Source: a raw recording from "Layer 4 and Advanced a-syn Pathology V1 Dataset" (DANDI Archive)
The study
Alpha-synuclein preformed fibrils, which seed Lewy-like aggregates, were injected into mouse primary visual cortex (V1). Neuronal calcium was then imaged in vivo, in layer 4 (Scnn1a-Cre:GCaMP8s mice, 3-6 months after injection) and at advanced pathology (Thy1-jRGECO1a mice, 11-13 months).

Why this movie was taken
It is one of many runs collected to follow V1 activity across mice and ages, not chosen for its content. It shows live Scnn1a-Cre:GCaMP8s mouse 1845, 6 months after injection; whether it received fibrils or was a control is not stated. The run is labelled DG, read as drifting gratings; stimulus times are not stored. Two-photon imaging of GCaMP8s, mainly in layer 4 excitatory neurons, brightens when they fire; aggregates are not labelled. Left: fluorescence, fixed contrast. Right: same field, dF/F above each pixel's 30th percentile in this clip, 0% (black) to +64% (white); fine speckle is noise and embossed edges are tissue motion. The clip is 150 frames over 59.6 s, 0.4 s apart, each averaging four 10 Hz frames (raw frames 327-926 of 1500), so faster events are blurred. Frames were rigidly aligned and smoothed; bleaching was not corrected. Scale not recorded; orientation may be rotated or mirrored.

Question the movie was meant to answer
During a visual stimulation run, which cells, if any, change in calcium signal, when, and how are any changes distributed across the field and over time?

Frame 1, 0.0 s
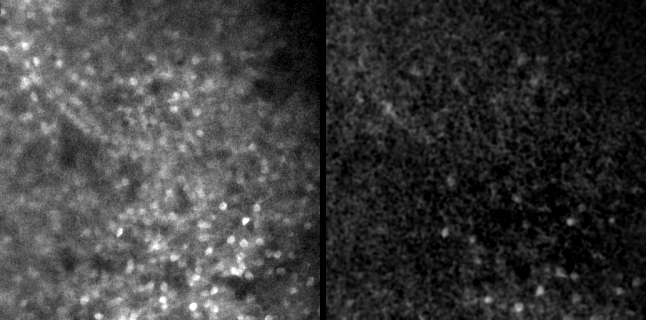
Excitatory layer 4 neurons of V1, the main cortical targets of visual thalamic input, make up most of this field. They carry GCaMP8s, whose fluorescence rises when spikes open voltage-gated channels and calcium enters the soma. In healthy mouse V1, a drifting grating drives the subset of cells tuned to its orientation and direction, while recurrent excitation and local inhibition shape how many join in. The run probes how that recruitment looks six months after injection. Fibril seeding could alter it through synaptic or inhibitory dysfunction, but this mouse's treatment is unknown and aggregates are unlabelled.

At the start the population is mostly quiet, with sparse activity. Many round somata are visible at rest, densest in two clusters, but their resting brightness mixes indicator expression, focus and baseline calcium, so it does not by itself mean firing. Only a handful of cells, mostly in the lower part of the field, stand above their own baselines, which suggests recent spiking in scattered neurons rather than a synchronous volley. The faint oblique streak in the close-up follows a linear structure, perhaps a vessel border or neurite bundle, and could be slight tissue motion. The dark gaps are probably vessels or their shadows. Without stimulus times, this activity could be evoked or spontaneous.

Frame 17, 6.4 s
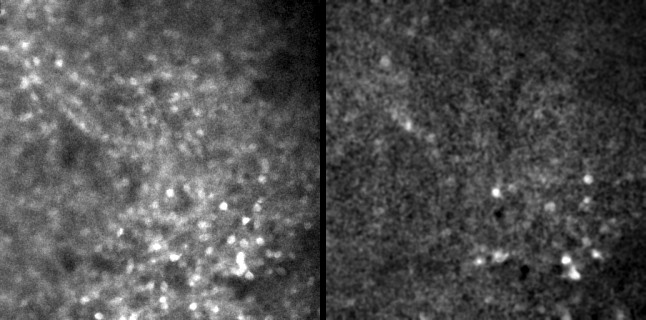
Layer 4 activity passes from one sparse group of neurons to another, with a lull in the lower field but not everywhere. The cells active at the start, including two neighbours at the lower edge, stay raised or brighten through about 1-2 s, then fall most of the way to baseline by 3.2 s. A right-side cell peaks later, at 2.8 s. While the lower cells are quiet, one upper-left neuron that has fired since 0.4 s flares again at 4.0 s, and an upper-right neuron flares with it. From 4.4 s a largely different set rises: a mid-field cell, an adjacent pair near the dark gap at lower right, and several scattered neighbours. Most are still raised at 6.4 s; the pair has been strong since about 5 s, and looks strongest at 6.4 s mainly because its surroundings brighten too.

In other V1 recordings GCaMP8s halves within a few tenths of a second after a visual stimulus ends (PMC10060165), so signals lasting 2 s suggest repeated spiking. The handover would fit a grating changing orientation and engaging differently tuned cells, but spontaneous ensemble activity could look the same. Quiet cells lie among the active ones, so recruitment is cell-selective. The field-wide haze rises and falls between frames, and could be shared neuropil activity or slight brightness or focus shifts, as could the oblique streak.

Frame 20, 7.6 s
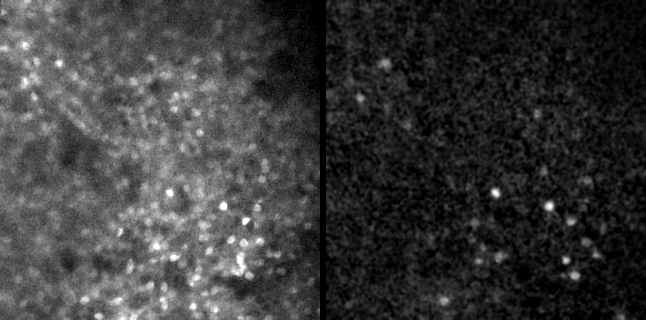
Recruitment in layer 4 builds to a peak at 7.2 s, when well-separated neurons are active together, and then thins. About twice as many cells are clearly raised at 7.2 s as around 6 s. Besides the mid-field neuron and the pair by the dark gap, they include cells at the lower edge, up the right side and at upper left. The mid-field neuron stays strongly raised throughout, more than 3 s after its group began to rise, which probably needs continued spiking. A neighbour toward the lower right, only weakly raised at 6.4 s, climbs to the display ceiling by 7.2 s and remains bright at 7.6 s. Two neurons at upper left also rise by 7.2 s; their dimming at 7.6 s is mostly the loss of the shared signal. The pair weakens after its 7.2 s peak, and a cell farther up on the right fades.

The group assembled over almost 3 s, from 4.4 s, so it is neither a single volley nor a travelling wave, yet its shared peak suggests some common drive. A grating exciting cells of similar preference could do this, with differing onset, adaptation or response phase, as could spontaneous ensemble firing. The diffuse signal is widespread at 6.8-7.2 s and drops by 7.6 s, so a shared neuropil decline or a brightness or focus shift exaggerates the somatic dimming.

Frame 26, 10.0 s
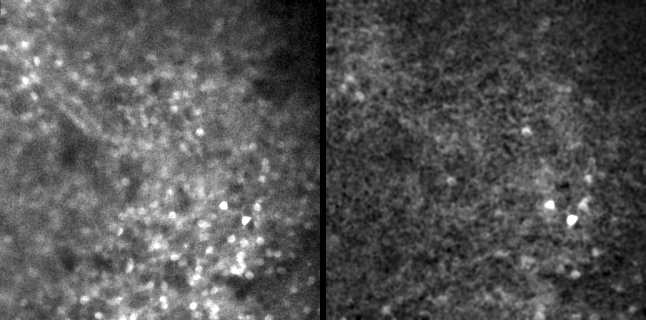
The ensemble that has been active since about 4.4 s winds down over roughly 2 s, and a smaller set of layer 4 neurons then fires strongly. The mid-field neuron keeps most of its signal until 9.2 s and loses it by 9.6 s; its stepwise dimming before that mainly follows its surroundings. It therefore probably kept spiking for about 5 s and then stopped fairly abruptly, since a drop within 0.4 s is about what GCaMP8s clearance allows. One upper-left neuron flares at 8.0 s and then declines, while the lower cell of the pair by the dark gap outlasts its partner.

At 10.0 s two neighbours that had stayed moderately raised reach the display ceiling together, the lower one most, and a previously quiet cell farther up joins them. Renewed spiking, perhaps driven by a new grating or by a spontaneous burst, would explain this, although the rise around them inflates the jump.

The diffuse signal drops at 9.2 s and rises widely at 10.0 s, almost equally over bright tissue and vessel shadow. Shared neuropil input or arousal could contribute, but the evenness, and the embossed texture at 9.6 s, make a brightness, movement or focus change plausible. None of these readily explains why the mid-field cell dims while its neighbours surge, so the recruitment still looks cell-selective.

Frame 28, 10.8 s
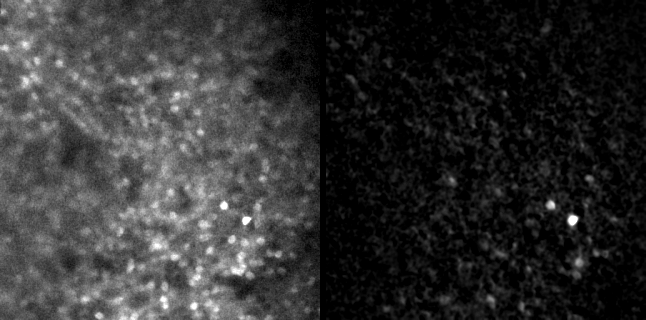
Layer 4 activity narrows to a few cells as the shared signal falls away. Of the two neighbours that surged at 10.0 s, the lower stays at the display ceiling, and its edges keep brightening through 10.8 s against a darkening background. It is therefore probably still firing rather than only clearing calcium. The upper holds at 10.4 s and is somewhat dimmer at 10.8 s, mostly in step with its surroundings. The cell farther up that joined them fades by about half, consistent with a short burst.

Near the dark gap, a soma flares at 10.4 s and is weaker at 10.8 s. It lies just above the lower cell of the earlier pair, but it is offset from that cell's former partner, which stays quiet, so it is a third neuron newly recruited.

The diffuse signal falls in both steps and nearly vanishes. This could be a neuropil volley decaying after its rise at 10.0 s, but a focus or brightness shift would look similar and would exaggerate the fading of weaker cells. The lower neighbour's gain while the background falls points to cell-specific firing, whether grating-driven or spontaneous.

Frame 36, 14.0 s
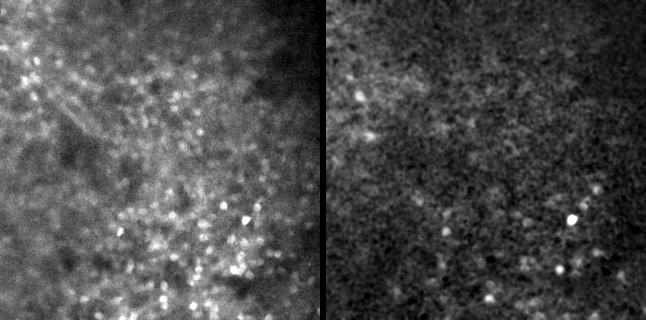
Layer 4 activity thins to nearly one neuron by 12.0 s, then a new, scattered group is recruited. The lower of the two bright neighbours never drops out. Its signal shrinks at about 12.0-12.8 s and is strong again by 13.6 s, so after nearly 4 s continued and then renewed spiking is the likely cause. Its upper partner fades by 12.0 s, and the cell above the dark gap peaks at 11.2 s before declining.

From 12.8 s, another cell bordering the gap lights up and stays raised through 14.0 s, joined by cells at the lower edge and farther right. At upper left, one neuron flares briefly at 12.8 s. The lower of two neighbours there is raised by 13.2 s and holds its level, while the upper begins to rise at 14.0 s. About a dozen cells are raised together by 14.0 s, few of them from the group active at 7.2 s. A new grating or a different spontaneous ensemble could recruit them.

The diffuse signal also jumps at 14.0 s, most at upper left. Neuropil input, or a brightness or focus shift, could cause this and inflate the somatic signals there.

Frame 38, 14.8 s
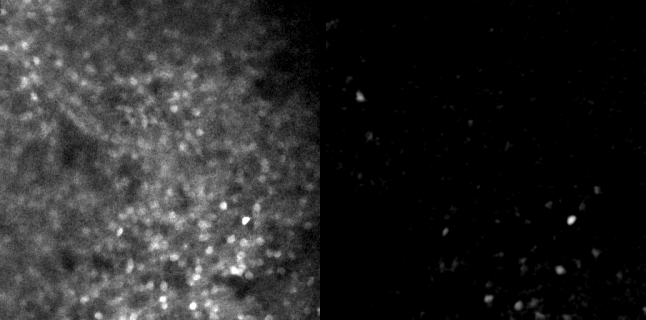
The group recruited around 14.0 s keeps firing for another 0.8 s while the shared signal that rose with it collapses. About as many neurons stand clearly above their own surroundings at 14.8 s as at 14.0 s, so their somatic signal does not simply follow the diffuse signal. At upper left, the upper of the two neighbours brightens sharply at 14.4 s as its surroundings darken, so it was probably spiking on its own account, and then eases a little. The lower one dims mainly with the background and is still raised relative to it, so its rise was not just haze.

The persistently active neuron remains the strongest, its apparent shrinkage being no more than the field-wide darkening, which favours continued spiking. The cell bordering the dark gap holds its signal on the same comparison. At the lower edge, the left of two neighbours stays raised and the right one, active earlier in the bout, remains visible.

The rapid fall is nearly equal over cells, neuropil and vessel shadow. A decaying neuropil volley could contribute, but a brightness or focus change fits its uniformity. Neither a grating response nor spontaneous firing can be ruled out.

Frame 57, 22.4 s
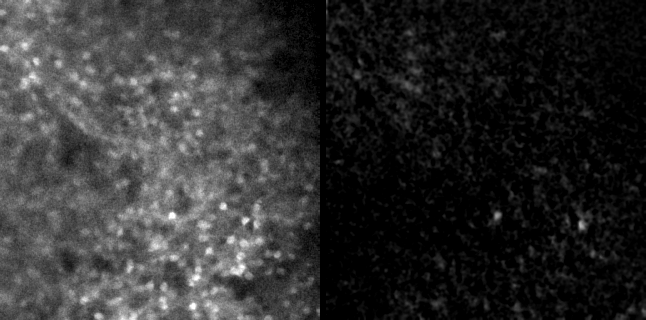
The long-active layer 4 neuron finally falls quiet, and the population passes through a near-silent lull before a broad rise. That neuron is still raised at 17.2 s and has lost its signal by 18.4 s. It stayed strongly active for about 7 s, which favours sustained or repeated spiking over slow clearance.

From 15.6 s the upper-right neuron that flared at 4.0 s fires again, peaking at 16.0 s, when both upper-left neighbours are bright too. All three rise amid very weak local haze, so they are firing on their own account.

By 20.0 s almost every cell is near baseline; the field is also at its darkest then, which deepens the apparent silence. At 21.2 s diffuse signal rises field-wide, most in an upper-left patch, with several somata above it. Shared neuropil input, perhaps to a new stimulus or with arousal, could do this, as could a focus or brightness shift. A neuron above the lower cluster fires at 21.6 s as that signal recedes.

By 22.4 s a mid-field cell weakly raised at 17.2-18.4 s stays bright, favouring cell-specific firing. A spot beside the formerly persistent neuron, bright at 21.6 and 22.4 s, adjoins a dark edge; its return makes a small active soma more likely than tissue motion alone.

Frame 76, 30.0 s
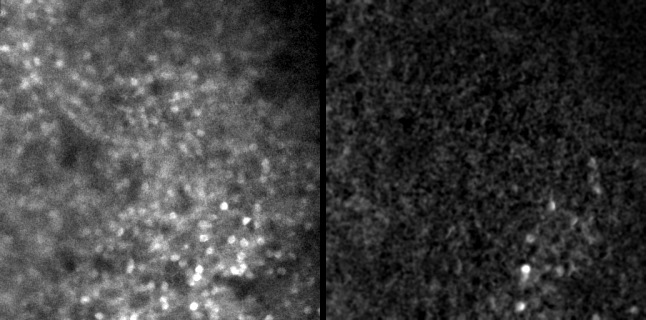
Firing concentrates in the lower cluster, where one layer 4 neuron to the left of the dark gap dominates through two bouts, the first shared with its neighbours. Its signal rises at 24.8 s, is at the display ceiling from 25.2 to 26.4 s, falls to about 30% above baseline by 27.6-28.8 s, and is at the ceiling again by 29.6 s. At 25.2-26.0 s the cell just above it, a right-side cell and two cells at the lower edge are strongly raised with it, then fade sooner or more slowly. The incomplete dip and return favour renewed spiking over slow calcium clearance. Before this, a neuron above the cluster peaks at 23.2 s, the mid-field cell fades by 23.6 s, and a neuron near the lower-right corner flares, as it does again from 28.0 s.

At 27.6 s the field is almost silent apart from a few scattered cells. At 28.0-28.8 s other lower-cluster neurons rise together for about a second, while the dominant cell is still low. Shared tuning to a grating or a spontaneous local ensemble could recruit each group.

The diffuse signal also rises from 28.8 to 30.0 s. Streaked, elongated edges at 30.0 s suggest tissue motion, so the rounder, repeated somatic signals there are the most convincing as firing.

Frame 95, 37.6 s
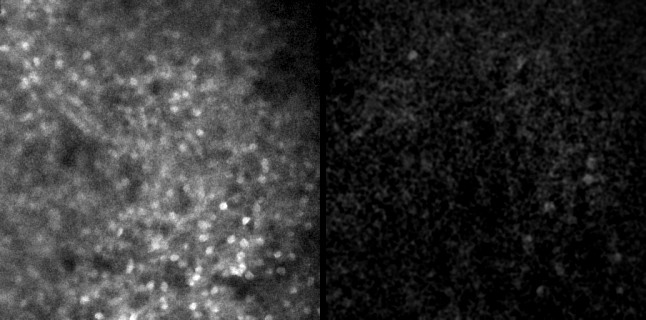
Several neighbouring layer 4 neurons in the lower cluster fire in an overlapping bout lasting a few seconds, then decline at different rates. The dominant neuron is at or near the display ceiling from 30.0 to 34.4 s, suggesting sustained or repeated spiking. The cell above it is bright at 31.2 s, weaker at 32.4 s and bright again at 33.6 s, so it probably fired twice, while the cell below has largely faded by 32.4 s. The group stays strong at 31.2 s, just as the diffuse signal drops, and its members are then round somata, which argues against haze or motion as the source.

An upper-left neuron flares at 31.6-32.4 s with little company nearby. By 35.2 s the two strongest cluster cells have lost about half their signal, but they tail off slowly and are still faintly visible at 37.2 s. The lower-right corner neuron stays active through 36.4 s. Meanwhile the upper-right neuron fires again, peaking at 36.0 s, and an upper-left cell is modestly raised at 36.4-37.2 s. At 37.6 s only faint scattered signals remain. Shared visual drive ending, or a spontaneous local ensemble subsiding, could explain the cluster's decline.

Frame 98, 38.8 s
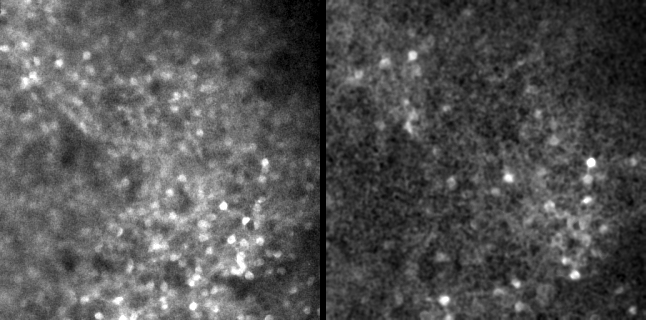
Layer 4 goes from near silence to widespread, almost simultaneous recruitment within about 0.8 s. At 38.0 s only a few cells are faintly above baseline. By 38.4 s an upper-left neuron and one on the right side have brightened, and at 38.8 s the right-side cell reaches the display ceiling. Cells below it, a mid-field neuron, others near the dark gap and at the lower edge, and more at upper left join it. The right-side and mid-field cells also brighten in the fluorescence itself, as round somata, so they are probably spiking.

Unlike the staggered handovers earlier, many distant cells rise within one or two frames, suggesting shared drive. Eight of the thirteen clearest were also raised at 6.8-7.2 s, so much of the same group appears to have been called up again half a minute later. A grating onset of similar orientation, reaching layer 4 through thalamic input, could do this, as could arousal or a recurring spontaneous ensemble. The diffuse signal climbs too, probably partly from neuropil, but elongated edges at 38.4 s suggest movement, which may inflate weaker responses. Many neurons remain near the surrounding level, so even this broad recruitment is selective.

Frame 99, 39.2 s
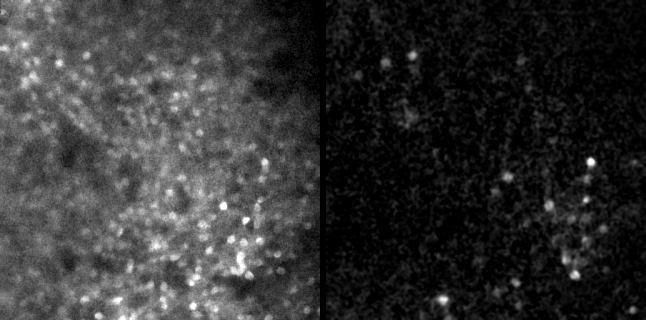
The ensemble recruited at 38.8 s is still active at 39.2 s, even though the signal around it has collapsed. The right-side cell remains at the display ceiling, and relative to their surroundings it, the lower-edge neuron, two upper-left neurons and a cell beside the dark gap are stronger than 0.4 s before. They are therefore probably still spiking, or had not yet peaked. The mid-field neuron is only slightly lower. A cell to its lower right keeps its signal and stands out as a compact soma, so its rise was not just haze; a weak one to its left does vanish, and may have been.

The diffuse fall spans the whole field, including cell-poor regions and vessel shadows, by nearly the same fraction. A synchronous neuropil volley ending could contribute, but a focus or brightness shift fits that uniformity at least as well. It makes the recruitment appear to shrink when most of its members persist. Distant cells keeping their signal together still favour a shared drive, whether grating-evoked or spontaneous.

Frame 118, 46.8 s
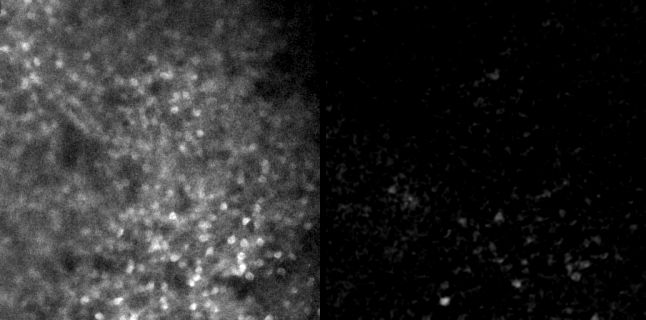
The broad recruitment breaks up by about 40 s, part of it returns at 41.2 s, and layer 4 activity then narrows to two neighbouring neurons. By 40.4 s most of the ensemble has fallen near baseline, consistent with spiking ending and GCaMP8s clearing. The right-side cell stays raised at roughly half its peak until 43.2 s, suggesting continued firing. At 41.2 s the lower-edge, mid-field and several right-side cells brighten again together, with a few new ones, so the drive that engaged them probably recurred.

A lower-cluster neuron, near baseline at 40.4 s, rises at 41.2 s and is at the display ceiling at 41.6-43.2 s. The cell just below it reaches the ceiling by 42.0 s. Both are also bright in the fluorescence, so they are probably spiking strongly or repeatedly, and they fade together through 44.4 s. They stand out at 42.4-43.2 s while diffuse signal is almost absent, so neuropil haze cannot explain them.

Diffuse signal appears at upper left at 44.4 s, then around the lower-right cluster at 45.6 s. This uneven pattern suggests regional neuropil input or local focus change rather than uniform brightening, though dark-bright edges indicate some movement. From 46.0 s the lower-edge neuron fires again, and at 46.8 s it is the main cell left as the diffuse signal collapses.

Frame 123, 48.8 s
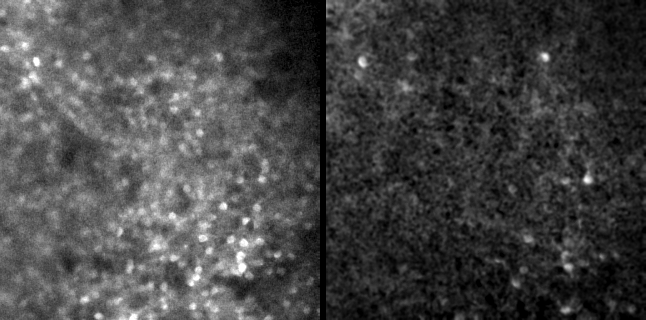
Layer 4 activity passes from the lower field to neurons far across V1's imaged patch, through staggered single-cell bouts. The lower-edge neuron and a lower-cluster cell are strong at 47.2 s, then fade by 48.0 s as their bursts probably end. Meanwhile an upper-right neuron, moderately raised at 47.2 s, climbs to its peak at 48.0 s, when the diffuse signal is almost absent, so haze cannot explain it. A thin extension below its soma may be calcium in a proximal dendrite, though slight motion could also draw it out.

At 48.4 s an upper-left neuron joins it, brightening in the fluorescence too. Both are still raised at 48.8 s, though relative to their surroundings each has already lost a good part of its peak. A right-side cell then flares within one frame, alongside weaker cells near the dark gap. The field-wide rise at 48.8 s, from neuropil input or a focus or brightness shift, may inflate those weaker responses. Differently tuned cells under a grating, or spontaneous firing, could produce this sequence.

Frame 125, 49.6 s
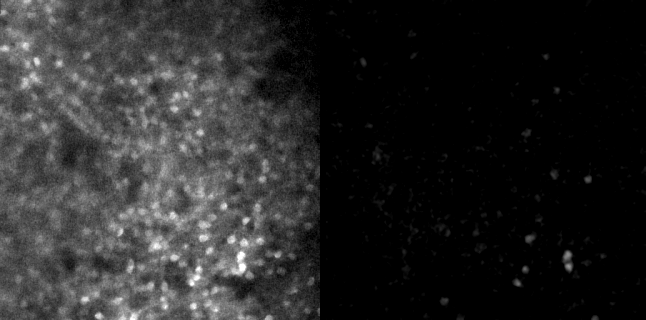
Layer 4 activity shifts back toward the lower cluster as the bouts in distant neurons end. The upper-left neuron, already past its peak at 48.8 s, loses most of what remains by 49.2-49.6 s, and the upper-right and right-side cells dim over the same frames. These falls begin while the diffuse signal is still widespread, so they probably reflect spiking that has eased and calcium clearing.

At 49.6 s the diffuse signal almost vanishes, yet two touching somata above the dark gap stand out more strongly, and cells to their left stay raised. Gaining or holding signal against a falling background favours renewed or continued spiking, so the weaker responses seen near the gap from 48.8 s were probably real. Shared tuning or local recurrent input could link these neighbours.

A faint curved row of spots at upper left at 49.2 s is nearly gone by 49.6 s; neuropil or slight motion would explain it better than somatic firing. The field-wide drop itself could be a neuropil decline or a focus or brightness shift.

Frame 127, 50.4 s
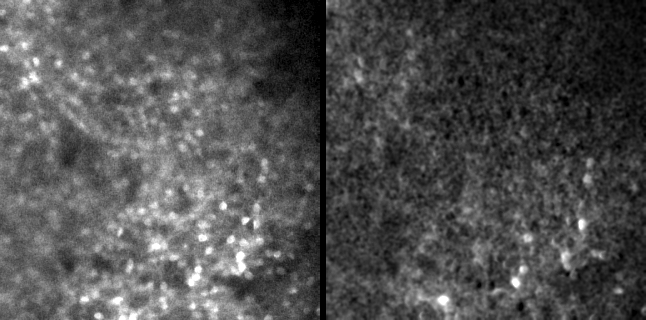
Firing in the lower field spreads from the touching pair above the dark gap to other layer 4 neurons, while shared signal returns. The pair is still bright at 50.0 s, although mostly because its surroundings have brightened, and at 50.4 s it is dimmer and blurred. Its firing has probably eased, but tissue motion at 50.4 s makes it hard to say whether it has stopped. Over the same step, a lower-edge neuron, the lower of the two cells left of the gap, and a cell above the pair that had been quiet reach the display ceiling. The last gains far more than the local haze, which favours new spiking; it looks elongated, so slight motion may add to its rise. The other two were already raised and gain less beyond the haze, so continued firing is enough to explain them.

The diffuse signal builds over both steps, more in the lower and left parts than at upper right, and dark, round patches remain among bright cells. This unevenness could reflect neuropil input around inactive somata, but local movement or focus change could also produce it. Grating-evoked and spontaneous recruitment both remain possible.

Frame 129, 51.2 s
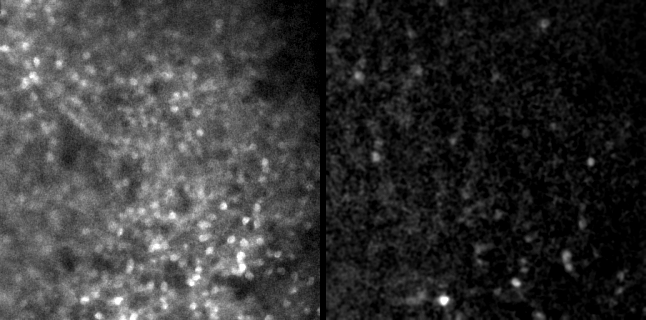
A scattered group of layer 4 neurons stays active across the lower field and beyond while the shared signal collapses around it, mostly in the last 0.4 s. Nearly as many cells stand above their surroundings at 51.2 s as at 50.8 s, so the narrowing in view is largely the background falling. The lower-edge neuron stays at the display ceiling and is still gaining relative to its surroundings, so continued or repeated spiking is likely. The lower of the two cells left of the dark gap also holds its level at 51.2 s, while its upper partner loses part of its signal. The elongated cell above the touching pair fades, consistent with a brief burst ending.

The touching pair smears into a streak at 50.8 s, probably through motion, then resolves into two round somata at 51.2 s. Both are still raised, so their activity has continued or resumed. Farther up the right side, the upper of two neighbours brightens at 50.8 s and outlasts the lower. A quiet cell on the left also emerges then and remains visible against the darker background, favouring new firing.

The field-wide drop could be neuropil decline or a focus or brightness shift, and it exaggerates the somatic fading.

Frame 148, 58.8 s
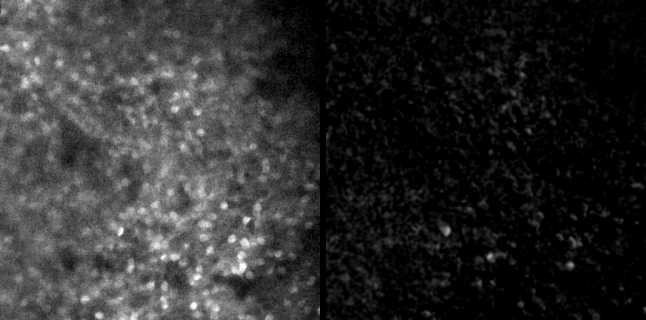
Layer 4 firing continues as brief, scattered bouts, broken by a near-silent lull, with one neuron at upper left standing out for its persistence. The lower-edge neuron declines step by step from its 51.2 s peak and is still weakly raised at 52.4 s, so its bout tapers rather than stopping. A cell near the lower-right corner is raised at 52.0-52.8 s. At 53.2-54.4 s upper-left neurons and cells around the dark gap are raised together amid wider diffuse signal, which may reflect shared drive.

One of these upper-left neurons climbs from 53.2 s to the display ceiling at 54.4 s. It is almost the only cell still bright at 55.2 s, when nearly everything else is silent, and has not fully faded at 56.4 s. A slow climb and more than 3 s of signal favour sustained or repeated spiking. A different neuron left of the gap flares at 57.2-57.6 s, brightening in the fluorescence too, and fades by 58.8 s, when only a few lower-field cells remain modestly raised.

Oblique streaks at 56.4 s suggest motion, and the tissue shifts more from 56 s onward than earlier, so many weak signals in these last seconds are doubtful. Without stimulus times, grating-evoked and spontaneous firing remain indistinguishable.

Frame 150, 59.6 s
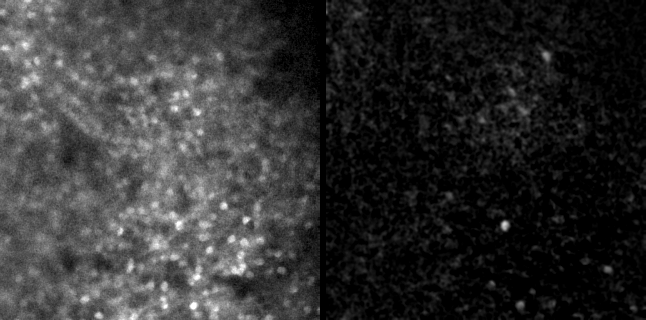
Layer 4 ends the clip as it has behaved through most of it, with one small group of neurons replaced by another. The three lower-field cells still raised at 58.8 s lose their signal, one of them by 59.2 s and the other two more gradually by 59.6 s, consistent with spiking having eased and calcium clearing. A lower-cluster neuron with no clear signal at 59.2 s is then bright at 59.6 s, as a compact soma that also brightens in the fluorescence, so it probably fired a burst within 0.4 s. The upper-right neuron, active several times before, flares in the same step, while a lower-edge cell, up since 59.2 s, stays modestly raised.

The weak diffuse texture at 59.2 s carries streaks that suggest motion. By 59.6 s it has receded except around the upper cluster, where local neuropil input or a focus difference could explain it. Recruitment remains sparse and cell-selective, but without stimulus times or treatment, neither grating tuning nor fibril effects can be inferred.

